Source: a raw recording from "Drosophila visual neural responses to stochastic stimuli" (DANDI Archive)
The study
The authors image neurons of the motion-detection circuit in the optic lobe of living fruit flies during visual stimulation. They alter ion channel expression in single cell types to ask how the timing of excitatory and inhibitory inputs relates to the speed tuning of the direction-selective T4 and T5 cells.

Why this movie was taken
It is one recording of many in a collection made to measure the response dynamics of individual cell types, with and without manipulation. This is a control female (Mi4_GC6f, no manipulation listed). Mi4 neurons, inhibitory medulla inputs to T4, express GCaMP6f (brighter when calcium rises). There is one grey fluorescence panel, by two-photon imaging at 930 nm. The clip runs 0 to 59.69 s (195 frames, about 0.31 s apart, each averaging 4 raw frames), assuming the stated 13 Hz; the series header says 3 Hz, taken to be an error. It is an excerpt from a longer session; the stimulus during it is not stored. Stored frames appear already motion-corrected, so black margins and jumps can occur; stripes or uniform flicker are probably stray stimulus light. Smoothing is 1 px, contrast is fixed, scale is unknown and orientation is arbitrary. Nobody chose the clip for its content.

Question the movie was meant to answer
Does Mi4 calcium fluorescence change over time during the session, and if so, where and how fast?

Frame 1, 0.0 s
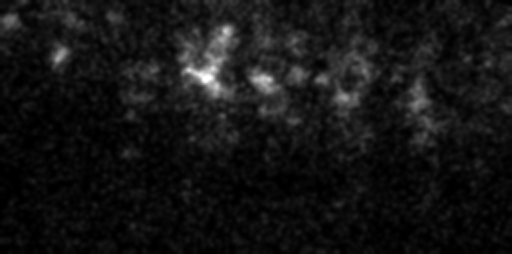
Mi4 neurons are columnar cells of the fly's medulla, roughly one per column, so the set forms a retinotopic map of the visual field. Each sends its processes through several medulla layers and, from other work, releases GABA onto T4 dendrites in layer M10. Mi4 responds to brightening with a slow, sustained depolarization. That lasting inhibition, offset in space from T4's faster excitatory inputs such as Mi1 and Tm3, is thought to help T4 reject motion in its null direction and to set the speed it prefers. Calcium entering the depolarized Mi4 processes binds GCaMP6f, so this control recording probes Mi4's normal timing, the baseline for flies with altered channels.

At the start, calcium-bound reporter is uneven across the array. One branched Mi4 process is much brighter than the rest, its arms meeting at an intense junction, while separate, dimmer patches lie along a band beside it, probably terminals or arbors of neighbouring columns. The tissue on one side of this band is nearly dark, so it probably holds few labelled processes. A single frame cannot separate high calcium from strong expression or better focus; whether the bright process fades, or dim neighbours brighten, will tell them apart.

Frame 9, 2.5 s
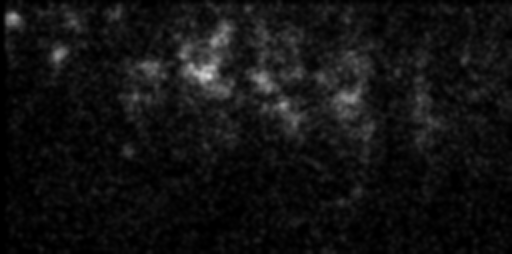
Calcium is probably falling in several Mi4 columns together. The original junction and arms hold until about 1.5 s, then lose roughly a fifth of their signal by 2.2 s while keeping their shape. Over the same second the first neighbour's patch, the next column's arbor and the process at the far end of the band each lose a quarter to a third. A decline lasting about a second is slower than GCaMP6f's own decay, so it would fit Mi4 repolarizing slowly as a drive shared by these columns wanes.

One structure goes the other way: just beyond the first neighbour, a faint diagonal branch becomes distinct from about 1.5 s and is clearest at 2.5 s, when the first patch is weak. It could receive opposite drive, or a small depth change could be bringing it into focus. The brain did shift sideways by 0.9 s, before the decline began, so fading alone cannot separate calcium from focus and my earlier test was too simple. Recovery of the same processes, without another shift, would favour calcium.

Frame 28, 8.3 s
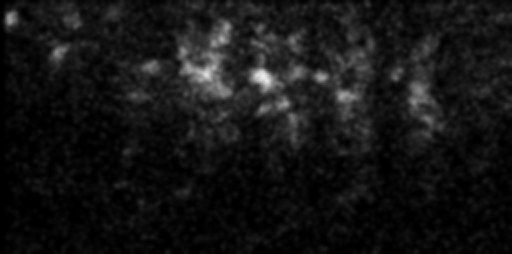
Calcium probably rises briefly in the brightest Mi4 process, and several seconds later rises together in the columns along the band. The original junction and arms recover to a peak at 3.4 s in the same place and shape, with no obvious sideways shift, which favours calcium over lost focus. The junction is back near its earlier low by about 4 s, however, and only fluctuates from then on, so this is a transient of about a second and not a long elevation.

The band columns follow a different course. The first neighbour's patch stays weak from 4.3 to 6.5 s, then doubles between about 6.5 and 8.3 s and rivals the original junction. The next column's arbor and the far-end process climb over the same period. A rise this gradual and this widely shared fits slow depolarization of several Mi4 cells by a common drive. Because the original process stays flat, a uniform change in illumination is unlikely. GABA release onto T4 would then rise along the band but not in the original column. The neighbour's finer branches look different at 8.3 s, so a small depth change may contribute.

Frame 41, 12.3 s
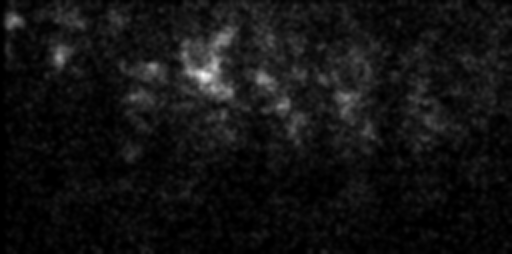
Calcium probably stays high across the band columns for several seconds, then falls in all of them. The first neighbour's patch peaks near 8.9 s, stays strong through 10.5 s, is weaker by 11.1 s and is dim at 12.3 s. The far-end process drops after 10.8 s and the next column's arbor follows by about 12 s. With the rise near 7.4 s, the band has been active for four to five seconds. A plateau followed by a decline over one to two seconds fits Mi4's sustained signalling under a shared drive that then ends.

The original junction also brightens, most strongly at 10.2 to 10.5 s, and returns to its earlier level by about 11.4 s. That peak is poor evidence for calcium, because the brain shifts sideways between about 8.9 and 10.2 s and the junction's shape changes with it. The isolated bright patch on the opposite side strengthens and weakens over the same seconds.

The other, faint patches on the opposite side become clearer from 11.7 s, as the band fades. Different local drive could explain this, but a slight tilt of the focal plane could also dim one side of the array while revealing the other.

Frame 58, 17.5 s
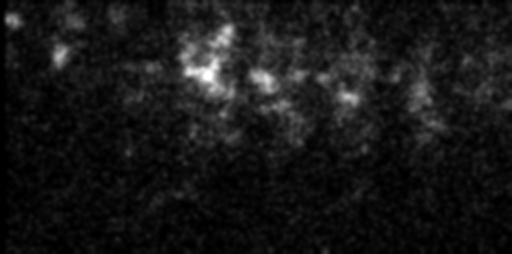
Calcium probably dips and recovers in the original Mi4 process, while the columns along the band stay quiet for about five seconds until they brighten together at the end. The junction dims modestly by 14.2 to 14.8 s, is intense again at 15.7 s and stays so, keeping its shape and place. This repeats its earlier fall and recovery, strengthening the case for waxing and waning drive to that column.

The first neighbour's main patch is weak from 13.2 to 16.9 s, then nearly doubles by 17.5 s, along with the next column's arbor and the far-end process. This joint rise takes less than a second, comes well after the junction's recovery, and falls about ten seconds after the previous joint rise near 7.4 s. The band columns therefore seem to share a drive that the original column follows little, if at all.

The faint patches on the opposite side fade mostly by 16.6 s, before the band brightens, so a single tilt of the focal plane explains the sequence less well. However, the neighbour's finer branches stay visible while its main patch is dim and look different at 17.5 s, so small depth changes may still contribute. A plateau like the earlier one would favour calcium.

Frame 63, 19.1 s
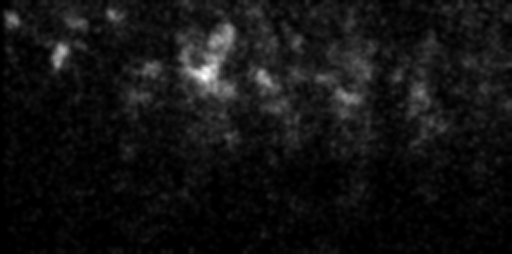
Calcium probably stays raised in several Mi4 columns at once, while the original process remains the brightest. Its junction and arms remain bright to 18.5 s and are only modestly weaker by 19.1 s, still in the same place, so whatever drives this column has probably not ended. Brightness alone cannot say it is the most active, because its expression may simply be higher.

The first neighbour's patch stays above its earlier low level but fluctuates, and is weaker and narrower at 19.1 s. The next column and the far-end process dip and recover with it, around 18.2 s and again at 19.1 s, so the band continues to change together. This only partly meets my plateau test: the activity outlasts a brief transient, yet it is less steady than the earlier plateau. The next column's arbor also looks like a ring at 18.5 s and a compact patch before and after. Such a quick change of shape fits small depth movements better than calcium spreading through the arbor, so these short shared dips should not be read as Mi4 responses. Overlapping activity again argues against strict opposition between the original column and the band.

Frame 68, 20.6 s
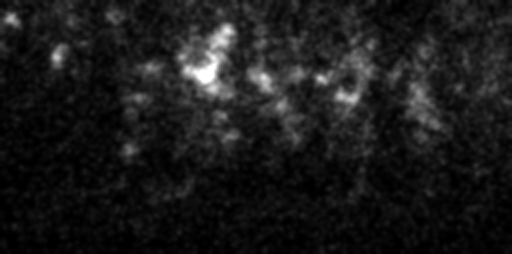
Calcium probably rises together in the original Mi4 process and several band columns, ending the modest weakening I described last. The junction and arms are dimmer at 19.7 to 20.0 s, then strengthen over about 0.6 s until the junction is at its most intense of this interval. The first neighbour's patch is also weak at 20.0 s and bright from 20.3 s, while the far-end process strengthens earlier, from about 19.7 s. An isolated bright patch on the opposite side does not follow and is weaker than at 19.1 s, so a uniform light increase is unlikely. Shared brightening across nearby points in view could drive these columns together.

Depth still matters. Signal smears at 19.7 s, probably from brain movement, so that part of the dip is not good evidence for falling calcium. The next column's arbor regains its ring by 20.3 s, suggesting a real arbor outline returning to focus, and the same shift could exaggerate the shared rise.

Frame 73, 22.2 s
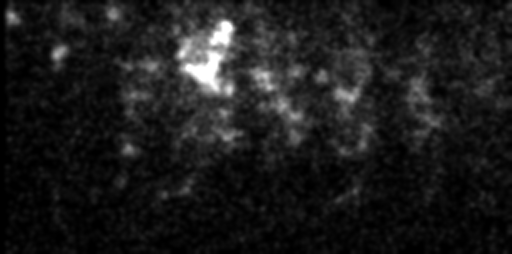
Calcium probably climbs further in the original Mi4 process, while the band columns hold their shared rise for about a second more and then start to decline. The junction dips slightly at 21.2 s, then junction and arms strengthen together over about a second and at 22.2 s reach their highest level so far, bright enough to saturate the display, so the true peak is higher. Because the whole arbor brightens in place, depolarization of this one cell is a better explanation than a single branch coming into focus. A gradual build-up fits Mi4's slow, sustained signalling, though the drive is unknown.

The first neighbour's patch holds through 21.8 s, and the next column's arbor is brightest at 21.5 s, extending the elevation that began near 17.5 s to more than four seconds. All three band columns are lower at 22.2 s while the original process still rises, so the two courses now separate. Thin neurites in the sparsely labelled tissue become more distinct from 21.2 s, and the brain shifts slightly sideways by 21.5 to 21.8 s, so small changes in focus may exaggerate this divergence.

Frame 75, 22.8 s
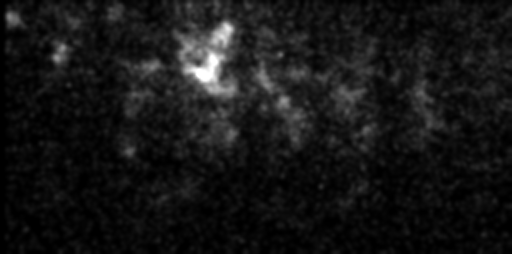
Calcium probably falls together in the band columns, ending an elevation of about five seconds. The decline is already under way at 22.2 s and continues through 22.5 to 22.8 s: within about a second the first neighbour's patch and the next column's arbor lose nearly half their signal, and the far-end process about two fifths. A shared fall over about a second, with no sideways shift of the brain, fits several Mi4 cells repolarizing as a common drive ends. It also follows similar shared declines near 2 s and 12 s, at roughly ten-second spacing. That regularity suggests a repeating stimulus, although the stimulus is not recorded here.

The original process does not follow this closely. It holds its high signal to 22.5 s and its junction keeps most of it at 22.8 s, while its arms dim more.

Depth may still contribute. The original cell's lower arm becomes a smooth hook, the first neighbour's patch becomes a thin streak, and the thin neurites in the sparsely labelled tissue weaken too. If the band recovers within a second as these shapes return, movement would be the better explanation; dimness persisting after they return would favour falling calcium.

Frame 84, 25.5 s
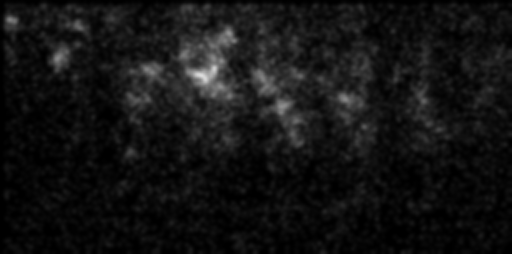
Calcium probably stays low in the band columns apart from one brief rise, and falls in the original Mi4 process late in this interval. The first neighbour's patch, the next column and the far-end process remain dim to 24.3 s although the original cell's lower arm has broadened again by 23.4 s. Dimness that outlasts the return of shape meets my test in favour of a real fall in calcium at 22.2 to 22.8 s.

The original arms settle at a lower level by 23.4 s. Its junction fluctuates but stays bright through 24.6 s, then junction and upper arm weaken by 25.2 s and further by 25.5 s, keeping the same forked outline in place. A decline over about a second fits waning drive and slow repolarization.

The first neighbour brightens at 24.6 to 24.9 s and is fading by 25.5 s, much shorter than its plateaus. The next column rises briefly with it, the far-end process only slightly, so these columns may share a short extra drive in an otherwise quiet period. As these fade, patches on the opposite side become slightly clearer, which argues against uniform dimming, though a focal tilt could contribute.

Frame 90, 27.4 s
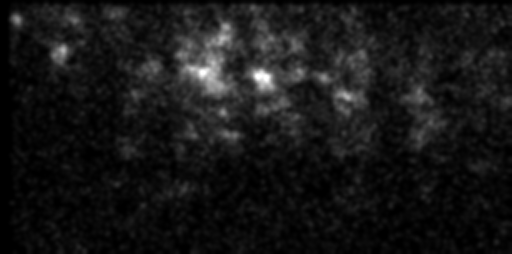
Calcium probably rises again in the original Mi4 process, followed by a sharper rise shared by the band columns. The fall I described last ends by about 26.2 s, when the junction is weak and blurred; junction and upper arm then strengthen over roughly a second, keeping their forked outline. This is another wane and recovery in the same cell, as expected if its drive fluctuates while GCaMP6f follows.

The first neighbour's patch stays weak through 26.8 s, brightens at 27.1 s and rivals the junction by 27.4 s, while the next column's arbor and the far-end process rise more modestly in the same second. This is the third joint rise, about ten seconds after the one at 17.5 s and twenty after the one near 7.4 s. Such regular spacing favours a repeating drive, probably the stimulus, over chance movement. The band's lag behind the original process repeats the order before 17.5 s, though two cases cannot show that drive travels between columns.

The diagonal branch beyond the neighbour's patch fades as the patch brightens, and the brain shifts sideways at 27.4 s, so depth change may exaggerate the neighbour's peak; a plateau after this shift would favour calcium.

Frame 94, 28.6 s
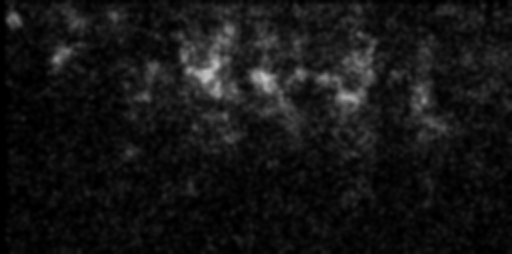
Calcium probably peaks in the original Mi4 process, extending the recovery I described last, while the first neighbour settles at a moderate level. The junction and both upper arms strengthen together to 28.0 s and are still bright at 28.3 s, consistent with depolarization across one arbor. By 28.6 s all are much dimmer with the fork still recognizable, so calcium may be falling, but one drop within about 0.3 s is abrupt for Mi4's slow repolarization and remains provisional.

The neighbour only partly meets my plateau test. Its peak is gone by 27.7 s, so depth change probably inflated it, yet a weaker signal persists to 28.6 s, which fits some sustained calcium. The next column becomes clearer from 28.3 s and holds as the original dims, arguing against a uniform light change. Its side arms and the neighbour's diagonal branch also become more distinct, however, so a focal tilt could be revealing the band while dimming the original process.

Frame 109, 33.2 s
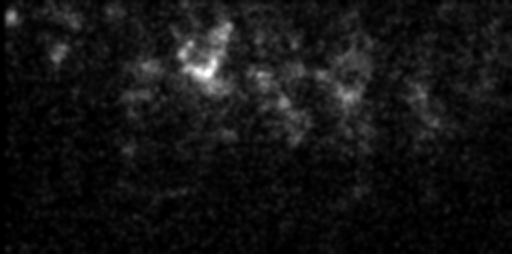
Calcium probably falls and recovers in the original Mi4 process while the band columns complete an elevation of about five seconds and then begin to decline. The original junction and arms are bright again by 29.5 s, so the provisional drop at 28.6 s was brief and probably owed more to movement than to repolarization. They weaken together by 30.8 s, stay lower to 32.0 s and are intense again by 32.6 to 33.2 s, a slower cycle in the same forked arbor that better fits fluctuating drive to that column.

The first neighbour's patch is strongest near 29.2 s, remains visible to 31.7 s and is dim by 32.6 s, supporting the sustained activity I could only partly accept before. The far-end process drops by 32.3 s. The next column weakens only slightly, and the base of its arbor stays bright to about 33 s, so the band columns do not switch off in exactly the same moment. This decline comes about ten seconds after the last one and again does not involve the original process, arguing against uniform light. The neighbour's diagonal branch becomes more distinct as its patch fades, the reverse of their exchange at 27.4 s, so a depth shift could exaggerate the neighbour's decline, unless the branch responds in the opposite sense.

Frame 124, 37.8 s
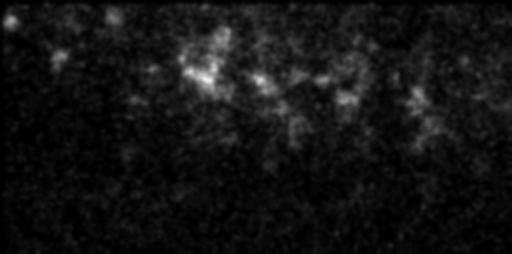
Calcium probably stays high in the original Mi4 process for about three seconds and then eases, while the columns along the band stay low until they rise together at the end. Its junction and upper arm are bright through 36.3 s except for a brief dip at 35.1 s, then weaker by 36.9 to 37.8 s. Such a long elevation fits Mi4's sustained signalling, and probably keeps the local inhibition onto T4 in place for most of that time.

The first neighbour's patch is weak through 36.9 s, begins to brighten at 37.2 s and is clearly brighter at 37.8 s, when the far-end process also strengthens; the next column joins at about 37.2 s. This is the fourth joint rise, again about ten seconds after the last, after a quiet period of about four to five seconds. The regular timing supports a repeating drive that reaches the band columns but barely moves the original one.

The neighbour's diagonal branch weakens slightly as its patch brightens, repeating their exchange at 27.4 s, and a patch on the opposite side appears as the brain shifts slightly. Depth change may therefore contribute to the size of this rise and to the original process's decline.

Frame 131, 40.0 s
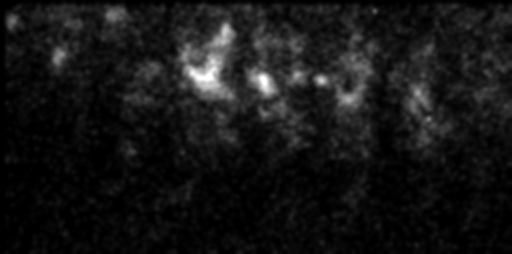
Calcium probably stays raised in the original Mi4 process and in the band columns, so they share more than two seconds of activity. The first neighbour's patch fluctuates, weakening at 38.5 and 39.1 s, but it never returns to its earlier low level. This supports real calcium in the rise at 37.8 s, and sustained depolarization would explain it better than one brief transient. The diagonal branch is visible alongside the patch at 38.2 s, so the two do not simply trade places with depth.

The original junction also stays bright, so its modest decline did not continue. From 39.4 to 40.0 s the neighbour's patch, the next column's arbor and the far-end process all strengthen, and at 40.0 s the original arms and lower extension fill in. The tissue with few labelled processes stays dark and the faint patches on the opposite side do not follow, arguing against uniform light. A rise shared along the band would fit a common drive. Its last step comes within about 0.3 s, with smoother, broader outlines, so better focus probably adds to it; continued brightness would favour shared drive.

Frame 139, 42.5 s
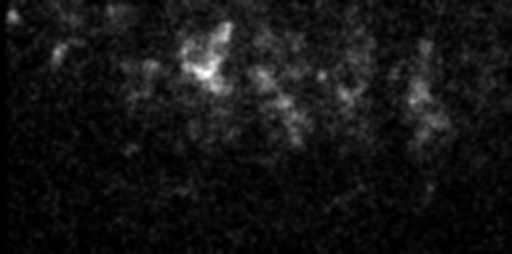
Calcium probably stays high in the band columns for another second and a half and then falls in most of them, while the original Mi4 process dips and recovers. Both the first neighbour and the original process are most intense at 40.3 s. The original junction and upper arm weaken to 41.2 s and are back by 41.5 to 41.8 s. The brain is displaced between about 40.3 and 41.2 s, so this short dip is weak evidence for falling calcium.

The neighbour's patch stays strong to 41.8 s, fades at 42.2 s and is dim by 42.5 s. The next column drops in the same step, while the far-end process holds. The band elevation has lasted close to five seconds, and this end comes about ten seconds after the previous one, as expected if a repeating drive has switched again.

The diagonal branch becomes distinct just as the patch fades. This exchange has now recurred at several of these transitions, and a slight shift of the brain accompanies it at 42.5 s. The focal plane may move from patch to branch at these moments, or the branch may respond in the opposite sense. If the patch stays dim once the branch fades again, repolarization of the neighbour would be favoured.

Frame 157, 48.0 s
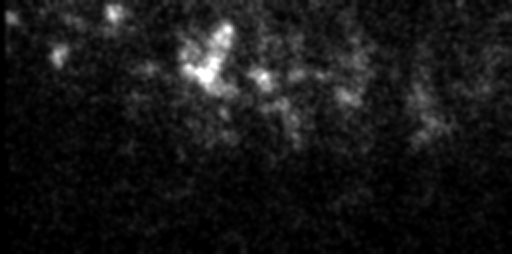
Calcium probably stays low in the band columns for about five seconds, wanes modestly in the original Mi4 process, then rises in several columns together. The original junction and upper arm ease to 43.7 to 45.5 s, recover partly by 45.8 to 47.1 s and are most intense at 47.7 to 48.0 s in the same forked outline. The far-end process, which had outlasted the other band columns, fades gradually to about 46.5 s; a decline this slow fits waning drive and slow repolarization.

The first neighbour's patch stays weak to 46.8 s, even as its diagonal branch begins to fade. That modestly favours a real fall in calcium by my last test. At 47.7 s the patch, the next column's arbor and the far-end process all brighten, about ten seconds after their rise near 37.5 s, so the recurring drive to the band has probably returned. The original process jumps in the same step, after a slower start of its own.

Patches on the opposite side strengthen at 47.7 to 48.0 s too, so a simple tilt of focus explains this less well than shared drive. But one appears abruptly, so depth change probably exaggerates the rise; a plateau would support calcium.

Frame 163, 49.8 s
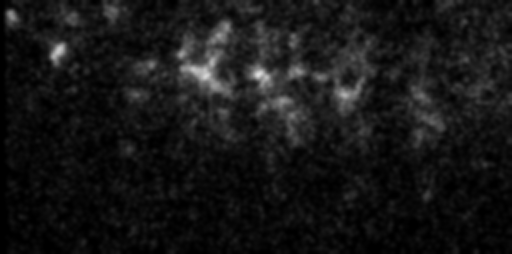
Calcium probably declines in the original Mi4 process over more than a second while its first neighbour holds a plateau, so the shared rise at 48.0 s separates into different time courses. The original junction and upper arm remain bright to 48.9 s, then weaken stepwise to 49.8 s with the fork still recognizable. This gradual loss fits waning drive and slow repolarization better than a sudden focal jump.

The neighbour's patch stays bright throughout, meeting my plateau test and supporting real sustained calcium in that column. Its diagonal branch remains visible beside it, so the exchange between patch and branch seen earlier cannot explain this elevation. The next column also keeps its signal, although its arbor alternates between patch and ring, probably as depth shifts slightly.

On the opposite side, one patch fades while the isolated one stays bright, arguing against uniform light or a simple tilt. Inhibition onto T4 would then outlast the shared rise in some columns but not others.

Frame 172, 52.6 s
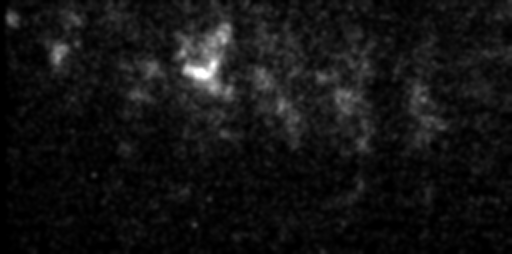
Calcium probably stays high in the band columns until about 51.4 s, completing an elevation of almost four seconds, then falls in all of them as the original Mi4 process recovers. The first neighbour's patch dips briefly at 50.2 s, is strong again to 51.4 s, weaker at 51.7 s and dim by 52.3 s. The next column's arbor and the far-end process decline over the same second, a pace that fits slow repolarization. The neighbour's diagonal branch fades slightly too instead of becoming distinct, so the earlier exchange between patch and branch does not explain this loss. The shared fall comes about ten seconds after the one near 42.5 s, again consistent with a repeating drive ending.

The original junction stays moderate through 52.0 s, so its earlier decline levelled off. It then strengthens at 52.3 s and is intense by 52.6 s, in the same fork, opposite to the band. The isolated opposite patch weakens before this rise and stays low, arguing against uniform light. Inhibition onto T4 probably shifts from the band columns toward the original one accordingly. Still, the junction sharpens at 52.6 s and a thin neurite appears below the next column, so better focus may exaggerate this last step.

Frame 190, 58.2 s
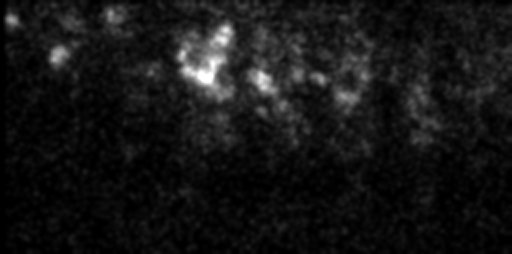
Calcium probably fluctuates in the original Mi4 process while the band columns stay low for about five seconds, and then rises in both. The original junction and upper arm stay strong to 53.5 s, so the increase at 52.6 s was not just one frame of better focus. They fall to a trough at 55.1 s, the junction is intense again by 56.0 s while its arm stays moderate, and both ease before strengthening together at 58.2 s. The brain is displaced between about 53.2 and 55.1 s, so the start of this sequence, and the isolated opposite patch's peak at 53.5 s, may partly reflect focus; the later recovery fits fluctuating drive.

The first neighbour's patch stays quiet through 56.9 s, brightens from 57.2 s and is strong by 57.5 to 58.2 s, with the next column following. This is another band rise, again about ten seconds after the last. It starts before the original process has rebuilt, so the lag I noted at 17.5, 27.4 and 48.0 s is not a fixed order, which weakens any case for drive travelling between columns.

The far-end process has not yet recovered at 58.2 s, so the band columns do not start together this time. The neighbour's diagonal branch weakens and the next column's ring returns at 58.2 s, so depth change may add to the rise.

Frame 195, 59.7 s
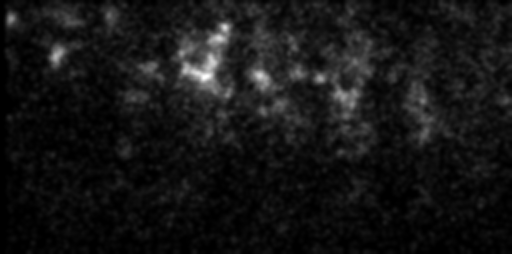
Calcium probably falls gradually in the original Mi4 process, while the band columns sustain their latest rise. The original junction and upper arm are most intense to 58.5 s, then weaken together to 59.4 s and level off, with the fork still in place; this pace fits waning drive and slow repolarization. The first neighbour's patch stays bright through 59.4 s and is slightly weaker at 59.7 s, the next column's arbor holds, and the far-end process, late to start, has now brightened as well. The band is therefore active together again while the original column declines, which argues against uniform dimming.

Across the clip, Mi4 calcium in the band columns probably alternates between about five seconds high and five seconds low. Six joint rises are centred near 7.4, 17.5, 27.4, 37.2, 47.7 and 58.2 s, and six joint falls near 2.2, 11.7, 22.8, 32.9, 42.8 and 52.3 s. Such regularity points to a repeating visual stimulus, perhaps a bright phase alternating with a dark one, answered with Mi4's sustained response. The original process shows no clear ten-second cycle and varies over one to several seconds. Without the stimulus record, neither course can be tied to contrast.

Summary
Mi4 cells tile the fly's medulla in columns. From other work, they are GABAergic, answer brightening with a slow response that lasts, and contact the null side of T4 dendrites, where they help suppress null-direction motion [PMC7069908, PMC8891015]. Here, GCaMP6f reports the calcium that accompanies their depolarization.

The main event is a shared cycle. The columns along the band, from the first neighbour to the far end, rise together about every ten seconds, near 7.4, 17.5, 27.4, 37.2, 47.7 and 58.2 s. They fall together near 2.2, 11.7, 22.8, 32.9, 42.8 and 52.3 s, spending about five seconds high and five low. The first neighbour's patch is about 1.8 times brighter in the high phase, the other two columns about 1.3 to 1.5 times. The brightest, forked process hardly follows this cycle: its junction differs by about 2% between phases. It instead waxes and wanes over one to several seconds and is strongest near 22.2 s. Inhibition onto T4 therefore probably switched together along the band but followed another course in the forked column. No lasting trend is evident.

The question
Mostly answered. Mi4 fluorescence changes, most regularly in the band columns, with a period close to ten seconds if the stated 13 Hz is right. Each transition takes about one to two seconds. Calcium is the best explanation: at least three columns change nearly together, the next column and far-end process keep almost the same outline in both phases, and sparsely labelled tissue stays dark. Another control recording shows a similar ten-second alternation in part of its field, although two others do not show it clearly. Brain movement contributes to single steps, as at 28.6, 41.2 and 53.5 s, and a small displacement that accompanies the cycle may change its size. A repeating stimulus is the likely cause, but without its record neither Mi4's delay nor its response speed can be measured.

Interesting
First, the band columns share a cycle that the forked process largely lacks. Its part of the visual field may not have received the stimulus, or it may be driven differently; I am confident in the difference, not the cause. Mapping each column's receptive field with local flashes would decide.

Second, the diagonal branch beside the first neighbour's patch tends to brighten when the band dims. It could belong to a cell responding in the opposite sense, or it could come into focus as the brain moves with the stimulus. My confidence in opposite signalling is low, because the branch is only about 15% dimmer in the high phase. Volumetric imaging of single cells with a red structural marker would test it.

Third, the forked process is the brightest structure throughout most of the clip. It could have higher resting calcium, stronger expression or better focus; I cannot rank these. A co-expressed red fluorophore and baseline recordings at several depths would separate them.

